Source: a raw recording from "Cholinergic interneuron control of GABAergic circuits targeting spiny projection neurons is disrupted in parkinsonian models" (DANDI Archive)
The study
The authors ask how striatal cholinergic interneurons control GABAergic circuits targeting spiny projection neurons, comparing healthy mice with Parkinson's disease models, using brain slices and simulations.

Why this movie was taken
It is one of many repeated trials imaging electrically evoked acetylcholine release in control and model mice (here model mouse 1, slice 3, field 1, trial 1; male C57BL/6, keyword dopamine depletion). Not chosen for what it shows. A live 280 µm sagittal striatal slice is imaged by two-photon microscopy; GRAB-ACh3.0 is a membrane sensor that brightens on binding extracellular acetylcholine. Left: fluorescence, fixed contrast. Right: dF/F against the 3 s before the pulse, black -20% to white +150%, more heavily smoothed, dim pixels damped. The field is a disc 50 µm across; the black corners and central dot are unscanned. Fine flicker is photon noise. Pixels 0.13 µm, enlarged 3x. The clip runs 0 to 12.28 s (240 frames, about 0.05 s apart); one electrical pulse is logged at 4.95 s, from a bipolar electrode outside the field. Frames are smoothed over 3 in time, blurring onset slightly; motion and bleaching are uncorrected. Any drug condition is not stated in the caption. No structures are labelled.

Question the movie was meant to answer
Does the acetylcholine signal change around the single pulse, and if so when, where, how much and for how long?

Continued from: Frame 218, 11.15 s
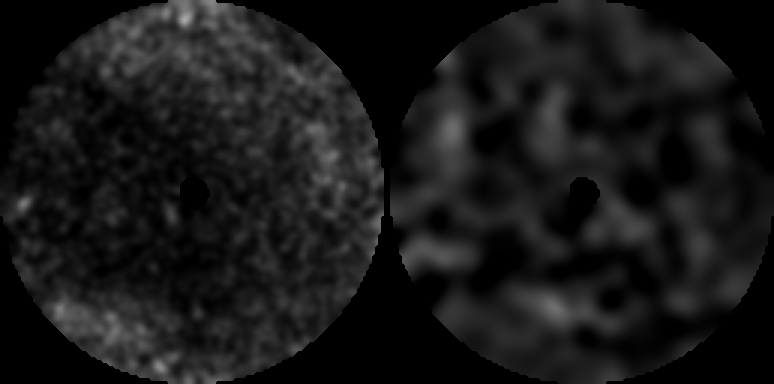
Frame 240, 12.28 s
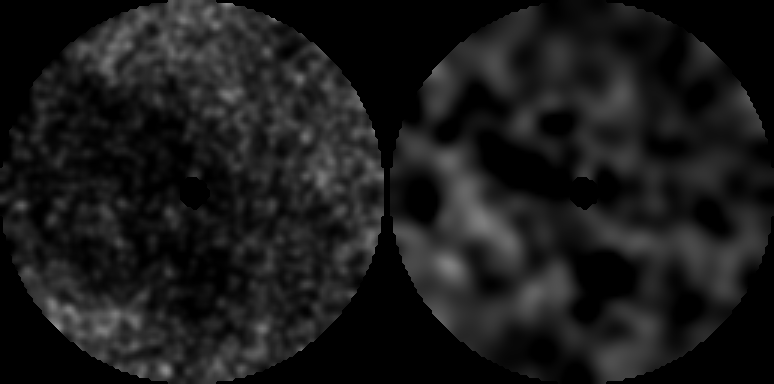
The striatal neuropil ends the trial at rest, 7.3 s after the shock, with no late, field-wide acetylcholine release. GRAB-ACh3.0 averages about 2% below its pre-pulse level, as slow bleaching would leave it. In the final frame, an elongated patch of about 40 to 55% appears in the sensor-poor zone beside equally abrupt dark patches. A spontaneous local release is possible, but noise is likelier, because flicker is stronger over the whole field in this frame, which probably averages fewer neighbours. The elongated punctum near the centre brightens at 12.07 s and is lost at 12.28 s without a clear dF/F rise, so it again gives no evidence of an active varicosity.

Overall, one shock evoked a single, broad acetylcholine signal that peaked within about 0.1 s at roughly 120% averaged over the field, halved by about 0.3 s, held near 30% from 0.6 to 0.8 s, and was near baseline by 2 to 3 s. This fits synchronous release from many cholinergic varicosities, followed by clearance and sensor unbinding, with the hold hinting at some lingering or late acetylcholine. Whether dopamine loss changed its size or duration needs many control trials.

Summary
Cholinergic interneurons fill the striatum with branching axons whose varicosities release acetylcholine, which diffusion dilutes and acetylcholinesterase hydrolyses. Until about 4.83 s the neuropil showed only noise-like GRAB-ACh3.0 fluctuations, which could hide unsynchronised tonic release. At 4.88 to 4.93 s, locked to the pulse within smoothing error, the sensor brightened, peaking across nearly all the neuropil by 5.04 s. The shock probably depolarised many axons together, so their varicosities released one synchronous burst. Inner tissue led the margins by up to a frame in this and five other trials, controls included, so that order is probably scan timing rather than spreading transmitter. Averaged over the field, the signal halved by about 5.25 s, held near 30% from 5.55 to 5.70 s, resumed falling, and was near baseline by about 7.3 s. Sensor unbinding alone does not explain that hold, so some acetylcholine probably lingered or was released late. No further field-wide release followed through 12.28 s; the last seconds sat about 2% below baseline, as slow bleaching would leave them.

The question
Yes, acetylcholine signalling changes around the pulse. GRAB-ACh3.0 rises at 4.88 to 4.93 s and peaks at 5.04 s, at about 120% above baseline averaged over the field and 110 to 150% in most sensor-bearing regions, taken from the unclipped fluorescence. The sensor-poor zone responds too, by about 45 to 55%. The signal falls to half about 0.3 s after the shock, to a quarter by 0.8 s, and is within a few percent of baseline after 2 to 2.5 s. Timing, size and duration are answered clearly for this trial, fine spatial detail only partly. Its peak exceeds those of three other model trials (55 to 87%) and two control trials (33 and 60%), but these overlap, and drug conditions are not stated, so they cannot show whether dopamine depletion altered the response.

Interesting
First, the decay paused. About 0.6 to 0.8 s after the shock the field still held a quarter of its peak, against 2 to 16% in five other trials, then fell faster again. Late spikes of cholinergic interneurons driven by glutamatergic input, asynchronous release or slower clearance could each do this; so could a brief focus shift. My confidence is good that it is more than noise, low about the cause. Repeated trials in this field, with and without glutamate receptor blockers, would test it.

Second, one sensor-bright margin still held about 83% at 5.29 s, when a comparable margin was at 58% and tissue beside the centre at 43%; the gap nearly closed by 5.75 s. Its peak was no higher, so acetylcholine clearance or the duration of release may vary over tens of micrometres. A spot about 2 µm wide past the centre also rose about 250%, twice its surroundings, and stayed high for half a second. My confidence is moderate for both in this trial. Repeated trials, with and without an acetylcholinesterase inhibitor, would show whether they recur.

Third, a sensor-poor zone some 20 to 25 µm across, cut off by the field's edge, rose only about a third as much as its surroundings. A fibre bundle is the likeliest structure. Some of its rise could be out-of-focus light, and its dim baseline makes the percentage sensitive to the detector offset. A structural stain would test this.

